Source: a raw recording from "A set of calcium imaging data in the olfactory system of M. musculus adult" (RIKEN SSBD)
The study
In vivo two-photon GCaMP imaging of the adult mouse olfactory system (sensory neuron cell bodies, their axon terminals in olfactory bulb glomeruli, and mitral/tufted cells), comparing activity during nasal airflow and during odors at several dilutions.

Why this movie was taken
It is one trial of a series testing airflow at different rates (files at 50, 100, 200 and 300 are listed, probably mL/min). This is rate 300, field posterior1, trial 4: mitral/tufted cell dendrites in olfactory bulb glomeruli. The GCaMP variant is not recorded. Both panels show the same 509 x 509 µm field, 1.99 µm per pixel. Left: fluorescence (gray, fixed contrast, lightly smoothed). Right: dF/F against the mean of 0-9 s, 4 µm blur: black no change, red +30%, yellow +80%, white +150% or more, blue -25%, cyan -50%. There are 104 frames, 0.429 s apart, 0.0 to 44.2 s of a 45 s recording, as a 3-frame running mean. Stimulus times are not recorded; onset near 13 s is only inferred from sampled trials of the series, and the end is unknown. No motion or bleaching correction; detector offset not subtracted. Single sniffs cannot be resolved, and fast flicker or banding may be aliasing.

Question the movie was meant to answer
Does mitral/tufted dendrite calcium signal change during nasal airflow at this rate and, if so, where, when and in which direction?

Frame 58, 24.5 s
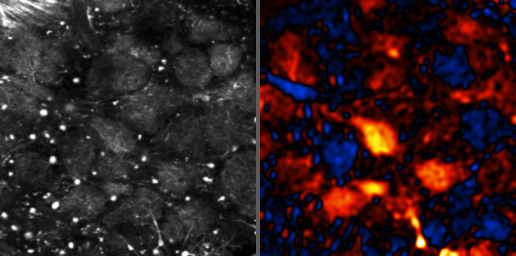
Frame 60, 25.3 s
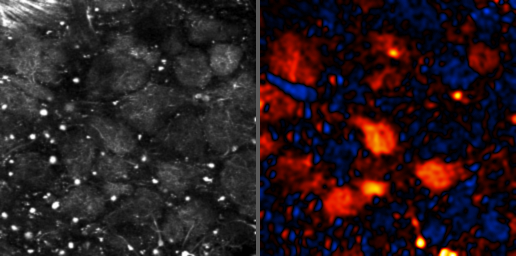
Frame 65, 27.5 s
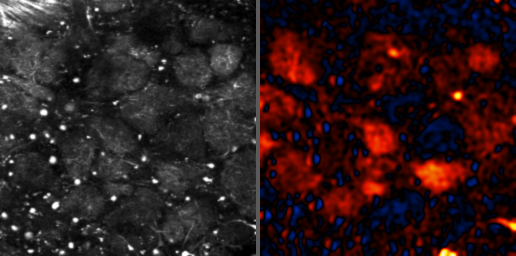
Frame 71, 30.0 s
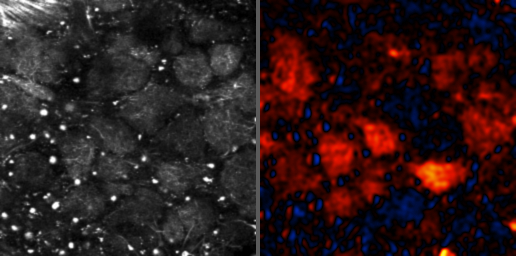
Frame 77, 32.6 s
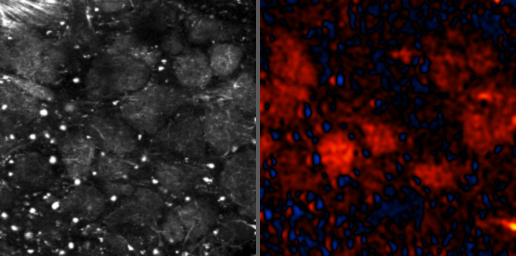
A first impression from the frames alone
Single cell fires after airflow ends and again in a separate bout. Frames: the spot emerges as the adjacent tufts go dark (24.5 s), stays near the top of the map to about 28 s, fades by 30 s and lights again at about 35.2-38 s in exactly the same place. The notes report recurrence of the post-airflow bout in the other trials at 300 and 200. Known: some juxtaglomerular neurons respond at odor offset. Inference: a mechanically driven off response, or rebound from inhibition, in one cell; the second bout suggests that it is intrinsically burst-prone, so the first may be triggered rather than encoding offset.

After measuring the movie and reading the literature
Neuron bursts twice during or after airflow
In one living mouse's olfactory bulb, a single small neuron gave two slow calcium bursts about 9-14 seconds apart in all six airflow recordings checked; at strong flow the first came as the air stopped (4 of 4 recordings), but at weaker flow it came while air was still on (2 of 2).

The claim is about one cell in one animal. The decisive tests, varied flow duration, recorded breathing and a run without airflow, are not in this dataset, so its cause is untested.

Nasal airflow excites many glomeruli in this field from about 13 to 24 s. One small cell body lights as the neighbouring tufts go dark, fades, and lights again, with peaks at 26.2 and 36.9 s, 37 and 21 baseline standard deviations high, in raw fluorescence as well as the dF/F map. Motion is half a pixel or less. The three-frame mean can shift an onset by about 0.4 s but cannot make two bouts. The first reader's observation is right.

It repeats in six of six movies, with none in the 12.9 s baselines. It was the only site with a discrete late bout in all six; a few others passed in four or five.

The offset interpretation holds only in part. The first bout starts at 24.5 s in four of four trials at rates 200 and 300, but at 20.2 s at 100 and 18.4 s at 50, when the right-edge tuft shows that air was still on. Those are single trials, and 200 and 300 do not differ.

A thin process links the cell to a patch in a glomerulus about 130 µm to its left. Chosen blind to the tested trial, the patch follows the cell in five of six trials and fails in the trial at 50. The middle of the process is weak. I expected this glomerulus to set the time of the bout. It does not stand out: a third to a half of responsive blocks are as constant at bout onset.

What remains, as inference, is a superficial or external tufted cell that strong flow keeps from bouting and that bouts as drive wanes, with a slow intrinsic process giving the second bout. A delayed onset response is a serious rival. Inhibition is not shown, because the negative values during strong flow lie within background error, and the soma brightened at onset at rate 50.

The nearest known work is PMC3578271, with juxtaglomerular OFF cells, rebound and intensity-dependent reversal in vivo. Rebound bursting of external tufted cells is known in slice, and slow repeated bouts on other time scales or in the accessory bulb. What is left as new is the combination of odorless airflow, a second bout about 10 s later, and a first bout that begins during weak flow. The source paper was not found, so it may show this cell.

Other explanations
1. Pure offset response. For: 24.5 s in 4 of 4 trials at 200/300, coinciding with the steep fall of the tuft; OFF juxtaglomerular cells are published. Against: starts during flow in 2 of 2 low-rate trials; second bout. About 10% as the whole account.
2. Delayed response to flow onset, later at higher rate. For: latency rises from 50 to 100 to 200/300. Against: 200 and 300 do not differ. Not separable without varied duration. About 20%.
3. Spontaneous slow burster reset by the stimulus. For: second bouts and small late bumps near 42-43 s in some traces. Against: no bout in six 12.9 s baselines. About 10%.
4. Network or breathing trigger. For: a glomerulus above the cell moves from slightly below baseline to +15-20% after flow. Against: that rise outlasts the bouts and does not track them. Respiration unrecorded. About 10%.
5. Glia, motion, focus or display artefact. Against: indicator in mitral/tufted cells per the record, a process, no motion, six repeats. About 5%.

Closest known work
Nearest: PMC3578271 (opened passages). In vivo imaging of mouse juxtaglomerular neurons; 3% of responding cells had OFF responses whose latency moved with odor duration; 4 of 7 inhibited cells fired above baseline after odor; some ON cells became inhibited at high concentration. Same: bulb-surface single cells active after stimulus end. Left as new: odorless airflow, a repeat bout about 10 s later, and a first bout that falls inside the stimulus at low intensity; none is described in the passages read.
PMC6620393 (opened passages): rat slices; vasopressin superficial tufted cells mainly inhibited by nerve stimulation, external tufted cells show rebound bursts. Possible mechanism; subsecond steps.
PMC4254087 (opened passages): mitral bursts over 100 s in anesthetized rat; far slower, spontaneous.
PMC7244196 and PMC4684409, opened passages: infra-slow or persistent activity of accessory-bulb mitral cells.
PMC8982644 (opened passages): mitral bursting in slice.
PMC11908152 (opened passages): mitral/tufted glomeruli with responses that fall at high odor concentration.
PMC3027679 (opened passages): flow rate and rat bulb activity; no single-cell rebound in the passages read.
PMC13116878 and PMC4219419, opened passages: airflow and basal glomerular activity; single-cell odor responses. No off bouts in the passages read.

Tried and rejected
Threshold set by the linked glomerulus: its level at bout onset is matched in constancy by 34-51% of responsive blocks, and in the trial at 50 it fell below 20% at 17.2 s, rose again, and the bout began at 18.4 s.
Onset response of the cell: spot-minus-ring and difference-of-Gaussian traces suggested one in all trials; maps show neighbouring structures at (194,100) and (207,98) as the main source at 100-300, but brightening on the soma at 50.
Inhibition below baseline: values at 300 are within plausible background error.
Unique cell: a loose search gave 117 spots raised after airflow; a stricter one gave only this site in 6 of 6 but others in fewer trials.
Right-edge tufts as the cell's own glomerulus: the process runs the other way.
200_1 was not opened (limit of five).

